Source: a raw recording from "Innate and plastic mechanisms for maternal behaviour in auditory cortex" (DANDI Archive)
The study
Isolated mouse pups emit ultrasonic distress calls, and virgin females can learn to retrieve them while co-housed with a mother and litter. The authors imaged calcium in excitatory or inhibitory neurons of female auditory cortex during tones, pup calls and altered calls, to ask how much sensitivity to calls is innate and how experience and oxytocin shape it.

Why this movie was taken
It is one of many recordings across animals, stages and sound sets, not chosen for what it shows. Mouse NV115 (C57BL/6), a co-housed virgin tested for retrieval every 12 hours, was imaged in vivo when she had just begun to retrieve. Pitch-shifted versions of a pup call were played; the session name suggests call p26 shifted by 3, 12 and 6 semitones (our reading). Sound times are not stored. One grey two-photon panel shows a calcium indicator (type not recorded) in excitatory neurons; cells brighten as calcium rises with firing. The excerpt is raw frames 457-690 of 1220, 59.14 s at about 0.26 s per frame. A 3-frame running mean (0.8 s) and light smoothing blur fast events. Contrast is fixed, gamma 0.7; motion and bleaching are uncorrected, so shifts in position or focus can mimic brightness changes. Scale not recorded.

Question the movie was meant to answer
Do excitatory neurons change brightness while pitch-shifted pup calls are played, and if so which ones, when, and together or separately?

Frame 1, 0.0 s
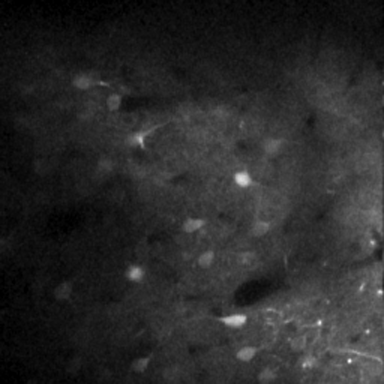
These are excitatory neurons in the auditory cortex of a co-housed virgin mouse that has just begun to retrieve pups. Sound reaches them through the auditory thalamus and local cortical connections. When a neuron spikes, voltage-gated channels admit calcium, the indicator binds it and brightens, and the glow outlasts the spikes as calcium is pumped out and the indicator lets go. Local inhibition usually keeps such responses sparse. Shifting a pup call's pitch tests how far a neuron's response generalises from the original call, tuning that experience and oxytocin may broaden or sharpen.

About fifteen somata stand out from dim neuropil, the mesh of axons and dendrites between them. Several taper into a process, and thin neurites with bright, bead-like spots crowd one corner, perhaps dendrites and axons of labelled cells. The dark oval among the cells is probably a blood vessel, which excludes indicator.

Three or four somata are much brighter than their neighbours, while most are faint. One frame cannot separate recent firing from high indicator expression, a cell lying better in focus, or an unhealthy cell with chronically high calcium. It is a reference frame, not a resting baseline, because the bright cells may still be glowing from earlier bursts. Activity will show as a soma brightening fast and fading slowly in place while the vessel and small dark gaps hold their shapes.

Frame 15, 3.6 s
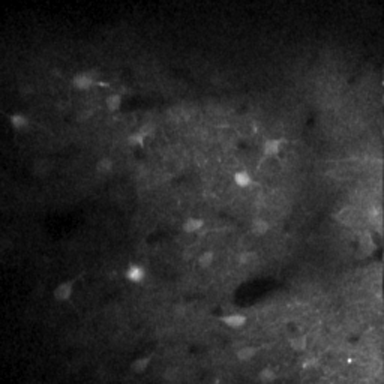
Several neurons brighten within about 2 s, probably because each has fired, while neurons active earlier clear their calcium. A multipolar neuron near the round cell lights up with its branching dendrites by about 1 s. The bright soma on the far side then nearly doubles between 0.8 and 1.8 s, the small tapering soma at the lower edge rises by about 2 s, and a soma at the field edge emerges from 1 s and triples by about 3.6 s. Each rises fast in a fixed place, as spike-driven calcium entry would make it do.

Meanwhile the beaded neurites in the corner fade together, and the central round neuron, the tapering neuron and the farther cell below the vessel dim gradually, which fits calcium clearance. A dendrite at rest can be too dim to see and appear only when calcium rises, so neurites coming and going need not mean that the tissue moved. The vessel and the small dark gaps between cells keep their shapes, and cells hardly shift sideways, so a large change of depth is unlikely, although a small one cannot be ruled out.

These rises come close together, which could reflect shared input to the area. Without sound times, it cannot be tied to a call.

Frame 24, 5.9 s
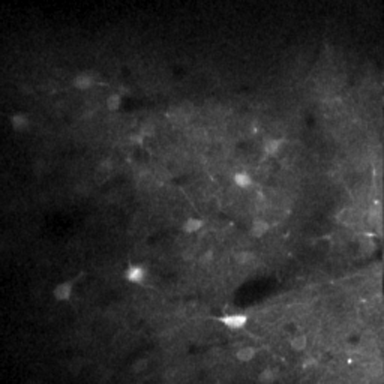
The tapering neuron beside the vessel very probably fires a burst of spikes. Its soma has been fading until about 5.1 s, then roughly doubles by 5.9 s within the same outline, and its processes appear with it, including a thin one leaving the soma on the corner side and a long fine neurite past the vessel that may be its dendrite. Calcium entry during a burst, spreading into the dendrites with back-propagating spikes, explains a rise this fast.

The burst comes within a wider, brief activation. The neuropil brightens by about 10% across the centre and sides of the field by 5.6 s, fine dendrites or axons light up among the central somata, the bright far-side soma begins another rise, and the neuron between the round cell and the vessel brightens slightly. Silent somata and the fixed bright spot barely change, so this is not a change in illumination. Shared synaptic input to the area could do it, but most somata do not follow.

The vessel and dark gaps hold their shapes, which argues against a different slice through the tissue. The multipolar neuron and the farther cell below the vessel show no burst of this size. A sound could have triggered the activation, but nothing here shows one.

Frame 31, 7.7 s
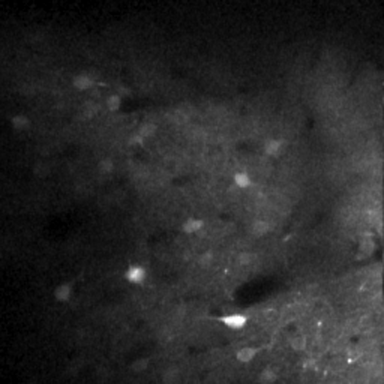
The tapering neuron holds high calcium after its burst, peaking at about 7.2 s and only just starting to fall by 7.7 s. Sustained or repeated spiking would do this, and so would the slow release of calcium by a GCaMP6s-like indicator; near-saturated brightness also hides small changes. Its thin process on the corner side and the long neurite past the vessel fade first, while the soma stays bright, as expected if thin processes clear calcium sooner.

The fine neurites among the central somata also dim, so the brief activation of the neuropil has passed. The bright soma on the far side shows its own transient, rising by about 40% to a peak near 6.4 s.

A second neuron is beginning to respond. The farther cell below the vessel gains a curved dendrite from about 7.2 s, before its soma has brightened much. Early dendritic calcium from synaptic input could show first, or the thin dendrite may simply reveal a small rise sooner than the soma. The somata, vessel and dark gaps stay in place, so a new focal depth is not needed to explain it. No rise is shared across the somata.

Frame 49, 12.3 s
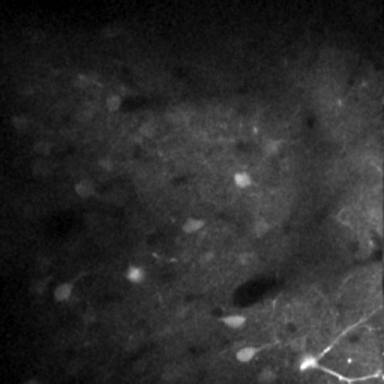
The farther neuron below the vessel fires a clear burst. Its soma brightens more than fourfold between 7.9 and 9.2 s, and a curved, forked dendrite and a long beaded process light up with it. The dendrite falls to half within about 1 s and the soma within about 2.3 s, at a fixed position while most neighbours hold steady. Spikes spreading back into the dendrite, followed by faster clearance from thin processes, explain this; in cortical pyramidal neurons imaged with GCaMP6s, rise and decay are likewise slower in the soma than in the dendrites (PMC6974354).

The tapering neuron fades to half over a similar time, keeping its shape, as calcium clearance after its burst predicts.

The corner neuron then fires. Its soma starts to rise at about 11.3 s and more than triples by 12.3 s, with two thick dendrites whose signal leads the soma by about a frame. Weaker rises occur on the far side, where one soma doubles by 11.5 s and another, with an ascending process, by 12.5 s. The strongest bursts here come one after another. Without sound times, they cannot be linked to calls.

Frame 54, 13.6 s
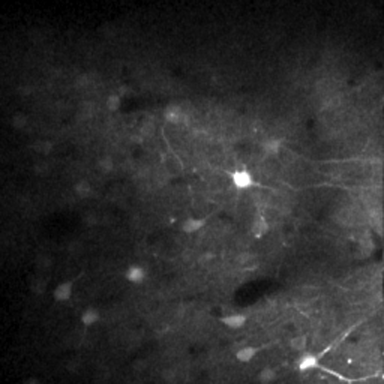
Several neurons now rise almost together, the most synchronous moment so far. The central round neuron goes from a dim disc to display saturation between 12.3 and 13.1 s, with short primary dendrites, as a strong spike burst would produce. Over the same second a soma near the upper edge roughly doubles and shows a descending neurite, a soma on the far side brightens about fourfold, and the multipolar neuron regains its branches. The corner neuron is still near its peak.

The neuropil joins in, brightening by about 16% around the central somata and by 8-14% elsewhere, and long neurites light up beside the round cell. The ring-like soma near the upper edge and the fixed bright spot scarcely change, so neither illumination nor detector gain explains this. A volley of input reaching many axons and dendrites, with only some neurons driven to spike strongly, is the likeliest account.

The vessel and dark gaps keep their shapes, so a jump to another depth is not needed, though a slight one cannot be excluded. Most somata still change little. Such a volley could be evoked by sound or arise spontaneously; without sound times the two look the same.

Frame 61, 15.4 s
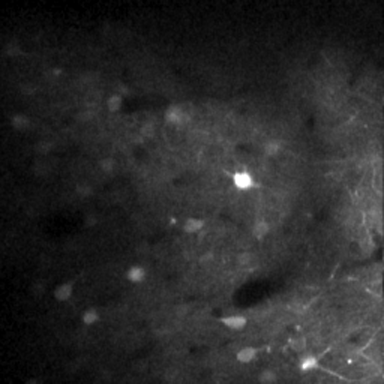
The neurons that fired together are clearing calcium, and no neuron newly bursts strongly. The long neurites beside the central round neuron and the upper soma's descending process fade first, followed by slow dimming of the somata. The bright spot at the base of the neuron below the round cell also fades. Faster clearance from thin processes explains this order. The neuropil returns to about its level before the volley.

The corner neuron loses roughly a sixth of its brightness by 15.4 s, while its thick dendrites shorten and thin, falling to half about 1.3 s after their peak. Its soma lags behind them, as after other bursts. The somata, vessel and dark gaps hold their places to within a small fraction of a cell, so this is a decay rather than a displacement.

The round neuron stays saturated, but its saturated core and the glow around it shrink from about 14 s, so its calcium is falling too, hidden by the display ceiling. A different set of fine neurites brightens weakly near the vessel and at the field edge, perhaps axons or dendrites of cells outside the plane.

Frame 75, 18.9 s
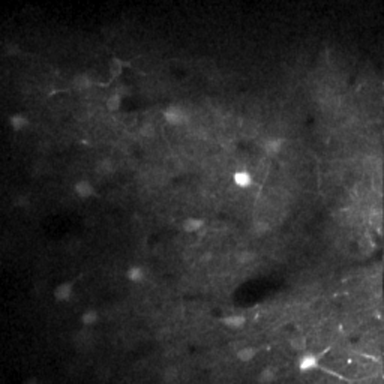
The corner neuron fires again. After decaying to about 16 s, its soma climbs by more than a third by 17.2 s, and its thick dendrites light up far across the corner at the same time before fading over about 2 s. A soma that rises and then falls slowly while its dendrites appear and go faster is what a second burst predicts.

Other neurons rise with it. A soma on the far side more than doubles between 16.4 and 17.4 s and shows a short process, another far-side soma brightens again, and the neuropil gains several per cent. A thin neurite beside the central round neuron glows by 17.7 s. Near 18.7-18.9 s activity moves to the upper edge, where a winding neurite and a pale soma appear and a soma at the field edge starts to rise.

The two neurons just below the vessel continue their smooth fading as calcium is cleared. The round neuron loses its dendrite stubs and its saturated core halves in area, so it is decaying slowly from a very high level. In another recording of this same field it rests dim and then lights up with its dendrites, so fixed overexpression is unlikely.

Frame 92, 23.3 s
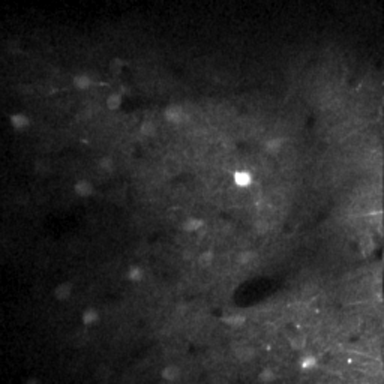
The central round neuron fires a second burst. It had been decaying until about 20.0 s; then fine dendrites reappear at 20.5-21.8 s, its saturated core more than doubles in area and its surrounding glow climbs again by about 21 s. Repeated bursts therefore account for its long brightness better than one brief burst or chronically high calcium, although saturation hides its true peak.

A second soma at the lower edge, distinct from the tapering one there, doubles between about 20.0 and 21.5 s and falls back by half in about 1.3 s. The somata near the upper edge gain calcium and become clearer up to about 21 s, while the winding neurite beside them breaks up and fades within a couple of seconds. A soma on the far side begins a new rise at about 22 s.

The corner neuron dims steadily from its second burst, losing its thick dendrites by about 20.5 s and about a third of its soma signal by 23.3 s. The farther cell below the vessel fades toward its resting level, so that it almost disappears. These are the slow declines of calcium clearance, and the vessel and dark gaps stay as they were.

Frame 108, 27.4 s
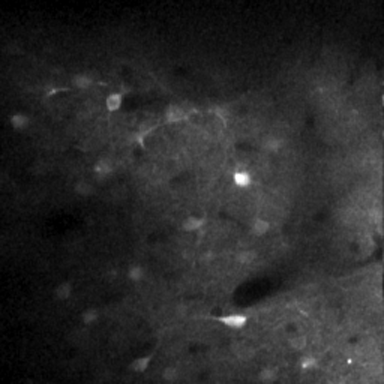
Several neurons fire in quick succession near the end of this interval. The tapering neuron below the vessel starts at about 25.6 s and more than doubles by 26.1 s, with its process and a long neurite beyond the vessel. The small soma at the lower edge follows, tripling by 26.9 s with an ascending process. From about 26.6 s the ring-like soma near the upper edge nearly doubles, and long arching processes, with a small triangular soma at one end, light up beside it by 27.4 s. Each rises at a fixed position while the vessel and dark gaps stay unchanged, so bursts of spikes are the likeliest cause. The order, spread over about 2 s, could reflect a sequence through connected cells or responses to separate sounds.

Earlier, the neuron between the round cell and the vessel fires more modestly. It rises about 1.8-fold by 24.3 s with its dendrite, then halves in about 2 s as calcium is cleared.

The long neurite past the vessel fades by 27.4 s, sooner than the tapering soma. The round neuron's saturated core loses more than half its area, so it is clearly decaying from its second burst.

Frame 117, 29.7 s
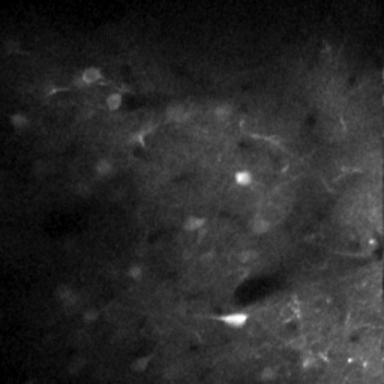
The tapering neuron fires again before its first burst has cleared. Its soma dips until about 27.6 s, then rises by about a third to a new peak near 28.7 s, so its long brightness comes from repeated bursts as well as slow decay. It remains very bright at 29.7 s.

The arching neuron near the upper edge and the soma at the other end of the arch peak at about 28.2-28.4 s and then fade, the thin arching process fastest. The ring-like soma beside them, which peaked at 27.4 s, also declines. A neighbouring soma near the upper edge then starts to rise at about 28.9 s and has nearly doubled by 29.7 s, now standing out as a ring. Calcium entry brightens the cytoplasm around an indicator-free nucleus, so firing alone can turn a faint blur into a ring.

Beaded neurites beyond the vessel and on the far side of the round neuron light up from about 28.9 s, in step with that soma; they may belong to cells outside the plane. The round neuron now falls below saturation over most of its soma, continuing a smooth decay. Somata, vessel and dark gaps keep their places.

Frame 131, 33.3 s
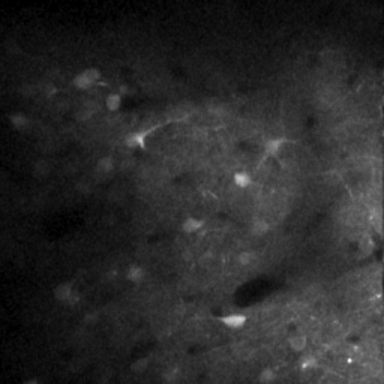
Two neurons fire nearly together at the end of the interval. The multipolar neuron beside the central round cell brightens from about 32.3 s and shows several dendrites by 33.3 s. Over the same second the triangular neuron toward the upper edge doubles and fills a long dendrite; this is the arching cell that fired at 26.6-28.2 s, now firing without the soma at the other end of the arch. Their neighbours hold steady and the vessel and dark gaps keep their shapes, so spike bursts explain this better than a change of depth. Two far-side somata begin to brighten as well.

The tissue does move sideways for about half a second near 30.2 s, by a small fraction of a soma, and then returns. That is too little, and too early, to produce the later rises.

The round and tapering neurons dim together and smoothly, each keeping its outline, as calcium clearance from both would produce. The tapering cell's process shortens sooner than its soma fades. No dark nucleus is evident in the round cell, but this slice may simply miss the nucleus, and its steady fall shows that its brightness is not fixed.

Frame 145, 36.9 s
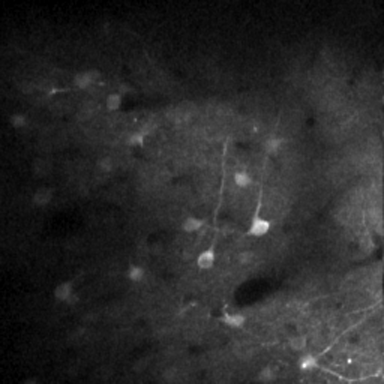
Two neurons near the vessel fire one after the other, the clearest activity so far. Each was a faint soma before. The one nearer the round cell starts to brighten at about 35.1 s, almost quadruples to a peak at 36.4 s, then dims slightly. The other rises from 35.6 s, reaches half its height as the first peaks, and is more than twice its resting brightness at 36.9 s. Long parallel dendrites light up with them, leading the somata by about a frame, probably the apical dendrites of pyramidal cells carrying back-propagating spikes. The darker centre of the second soma is consistent with indicator excluded from a healthy nucleus. The corner neuron then starts to fire, filling two long dendrites by 36.9 s.

Before this, two far-side somata double by about 34.3 s. The multipolar neuron peaks near 34.3 s and the upper triangular neuron near 33.5 s; both then fade over about 3 s, as calcium clearance predicts.

The vessel, small dark gaps and fixed bright spot barely change, so the neurons' own calcium is changing. Strong bursts remain limited to a few cells, staggered by about half a second, while the neuropil rises by several per cent by about 36.3 s. A link to calls cannot be tested without sound times.

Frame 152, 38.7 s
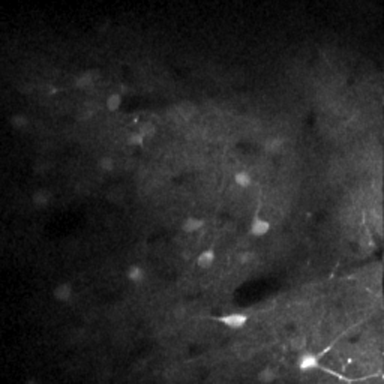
The two neurons beside the vessel are clearing calcium after their bursts. Their somata dim steadily from about 37 s at fixed positions, and their apical dendrites, which halve in 1.0-1.3 s, fade more strongly, one almost vanishing by 38.7 s. Thin dendrites have more membrane per volume, and in other cortical neurons imaged with GCaMP6s calcium signals also rise and fall faster in dendrites than in the soma (PMC6974354).

The corner neuron peaks at about 38.1 s. The far part of its upper dendrite is already dimming while its soma is still near maximum, the same order.

The tapering neuron just below the vessel then fires again. After fading from its earlier bursts, its soma rises nearly twofold between about 37.9 and 38.7 s together with its process pointing away from the vessel. The curved neurite that had shown beside it faded just before, and probably belongs to another cell. Vessel, dark gaps and fixed bright spot stay as they were, so a shifted slice is unlikely.

The neuropil dims over these seconds after its earlier rise. Strong activity again involves only a few neurons, one after another.

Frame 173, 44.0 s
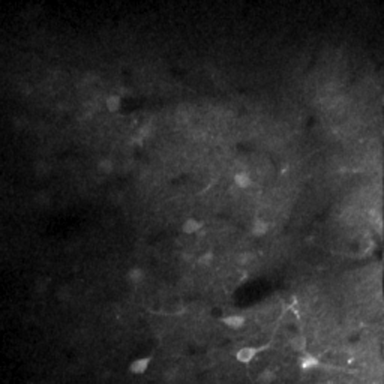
Most neurons that fired earlier are clearing calcium, and then the tissue itself moves. The pair beside the vessel and the tapering neuron fade in place, and the neuropil sinks to its lowest level by about 40 s while the fixed bright spot is still sharp, so activity probably lulls. From about 40.2 to 42 s the cortex jumps sideways and briefly blurs: the bright spot smears and the dark gaps lose contrast. The animal may have moved. Changes in these 2 s, including the corner neuron's regained brightness and the short neurite above the vessel, cannot be assigned to firing. The spot is sharp again at 42.5 s, although smaller shifts continue.

The small tapering neuron at the lower edge then fires. It brightens about sixfold between 41.7 and 43.0 s, and the rise continues after the image has settled.

From 43.8 s the farther cell below the vessel lights up as a ring with a forked dendrite. It is the neuron that fired at 8-9 s, with the same soma, curved dendrite and fork, so it has probably fired again. Bead-like branches at the fork show from about 43.0 s, before the soma; early dendritic calcium could do this, but another cell's neurite or the recent movement could contribute.

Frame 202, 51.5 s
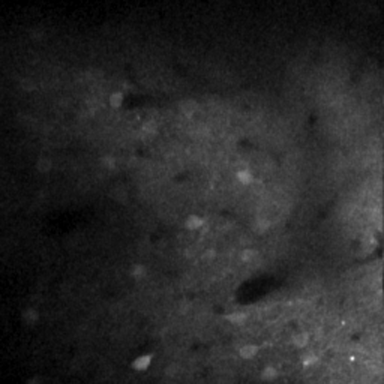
The auditory cortex is mostly returning toward rest, with calcium being cleared from the recently active neurons. The farther cell below the vessel peaks at about 44.5 s. Its dendrite halves within about 1 s and is nearly gone by 46.6 s, while its soma takes about 2.6 s to halve and fades in place over the whole interval. That order again fits faster clearance from thin processes. Its forked, beaded branches fade alongside the dendrite, so they probably belong to this cell. The corner and tapering neurons also dim, leaving faint somata.

The field slides sideways by a small fraction of a soma from about 46 s, but the vessel and nearby dark gaps keep their shapes. A large depth change is therefore unlikely, though slight movement may help hide fine processes. The neuropil brightens weakly at about 46.6 s, with no strong burst in any neuron we can follow.

The lower-edge neuron is the exception. After dimming until about 47.6 s, it doubles by 48.9 s with an ascending process, then loses about a third of its brightness by 51.5 s while its neighbours do not rise. A new spike burst explains this. Activity remains sparse, and its relation to the calls is unknown.

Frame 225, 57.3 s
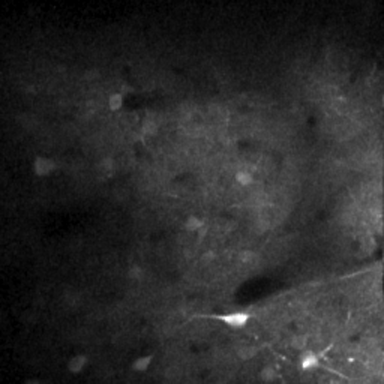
Two neurons fire strong spike bursts in sequence, ending the relative quiet. The corner neuron starts at about 54.0 s, and by 55.0 s its soma has nearly tripled and two long dendrites are brilliant. The dendrites fall to half in about 1.3 s and have shortened by 57.3 s while the soma stays bright, again fitting faster clearance from thin processes. Between 56.3 and 57.3 s the tapering neuron just below the vessel jumps from faint to near saturation at a fixed position. Its process lights up too, along with a long neurite past the vessel that may be its dendrite.

Both cells have fired like this earlier in the recording, from the same places and with the same processes, and the vessel and dark gaps hardly change, so repeated firing explains the rises. The field slides sideways by a small fraction of a soma, too little to reveal a cell.

A beaded neurite beside the round cell glows at about 53.2-54.8 s with no clear parent soma, perhaps from a neuron out of plane. A soma at the far edge rises from about 53 s, more than doubles by 55.6 s, then fades. Strong activity remains staggered, with some neurons recurring; a link to calls stays untested.

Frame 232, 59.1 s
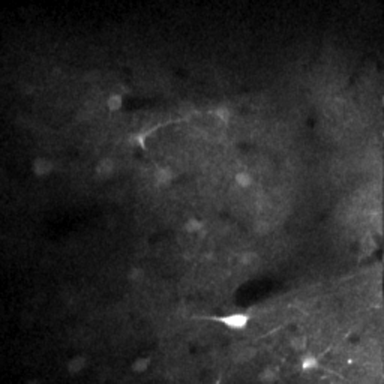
The upper neurons fire about a second after the tapering neuron. From about 57.3 s the triangular soma near the upper edge and its arching process brighten, the soma tripling by 58.9 s, and a soma at the other end of the arch doubles. The ring-like soma beside them rises by half to a peak near 57.9 s, and a pale soma below the arch brightens by about half. Calcium entry filling these cells explains why outlines appear and the ring looks more even. The neuropil brightens with them, by about 13% around the central somata at 57.9 s, so many axons and dendrites are active at once although few somata fire strongly.

The set and order resemble 26-28 s, when the tapering neuron was again followed within about a second by the ring-like soma and the arch. That could be a recurring ensemble driven by the same input, but two occurrences can also arise by chance.

The tapering neuron stays saturated while the long neurite past the vessel fades from about 58.6 s, probably by faster clearance. The corner neuron dims slightly. The field slides sideways by a small fraction of a soma, but the vessel and dark gaps keep their shapes. Any link to calls remains untested.

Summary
Excitatory neurons in auditory cortex receive sound input from the thalamus and local circuits. Spiking admits calcium that brightens the indicator, and clearance dims it over seconds. Inhibition usually keeps this firing sparse.

Here many neurons brighten within about a second and fade over several, in place: the tapering neuron (5.4-6.1, 25.6-28.7, weaker at 38.1-38.7, and 56.3-57.6 s), the farther cell below the vessel (7.9-9.2 and 43.8-44.5 s), the corner neuron (11.3-12.5, 16.4-17.2, 36.6-37.6 and 54.0-55.0 s), the central round neuron (12.3-13.1 and 20.2-21.2 s), the pair beside the vessel (35.1-36.9 s, one also at 23.6-24.3 s), the lower-edge cell (25.9-26.9, 41.7-43.0 and 47.9-48.9 s) and the arching upper neuron (26.6-28.2, 32.8-33.5 and 57.3-59 s). Dendrites often light up with the soma and fade sooner.

These are probably firing, not focus. The vessel and small dark gaps keep their shapes through every such rise except those near 40-42 s, when the tissue visibly jumps and blurs. Small depth shifts at other times remain possible and could affect faint neurites.

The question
Partly answered. Excitatory neurons do change brightness during the session, strongly and repeatedly in a minority. Many somata change little. The bursts are neither fully separate nor population-wide: they cluster in time somewhat more than when each cell's timing is shuffled (about 2% of shuffles were as uneven), as at 12-13.5 s and 26.5-28.5 s. The neuropil also brightens across much of the field in brief pulses of up to about 16%, notably near 5.6, 13 and 57.9 s, while silent somata stay steady. This suggests shared input that drives only some cells to strong firing. The cells were chosen for visibility, and neuropil light leaks into faint ones, so the clustering is tentative.

Whether calls cause any of this is not answered. No regular period was found in the bursts, and without sound times evoked and spontaneous firing look alike, so pitch preference cannot be judged. Temporal averaging and display saturation limit timing and size. One animal at one stage says nothing about learning or oxytocin.

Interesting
1. At 25.6-28.4 s and again at 56.3-59 s, the tapering neuron fires and is followed about a second later by the ring-like soma, the arching neuron and the soma at the far end of its arch. This could be a recurring ensemble driven by a particular sound. Confidence is low, with two occurrences, and the arching neuron also fires without that soma at 33 s. Sound times and longer traces would test it.

2. The round neuron stays saturated from about 13 s until nearly 28 s, then returns to a steady dim level by 40 s. Its dendrites and surrounding glow return at 20-21 s, so at least two bursts prolong it. In another recording of this same field it rests dim before lighting up again, which argues against fixed overexpression. Confidence is good. Unsaturated traces with targeted spike recording would give burst size.

3. Long dendrites mostly fall to half in 1.0-1.3 s, against 2-5 s or more in their somata, and some rise about one frame earlier. Back-propagating spikes with faster clearance from thin processes fit, and other work finds the same slower kinetics in somata (PMC6974354), though dendritic input could contribute. Confidence is good for the faster fall and low for the lead, because three-frame averaging blurs timing. Faster volumetric imaging could show whether soma or dendrite leads.

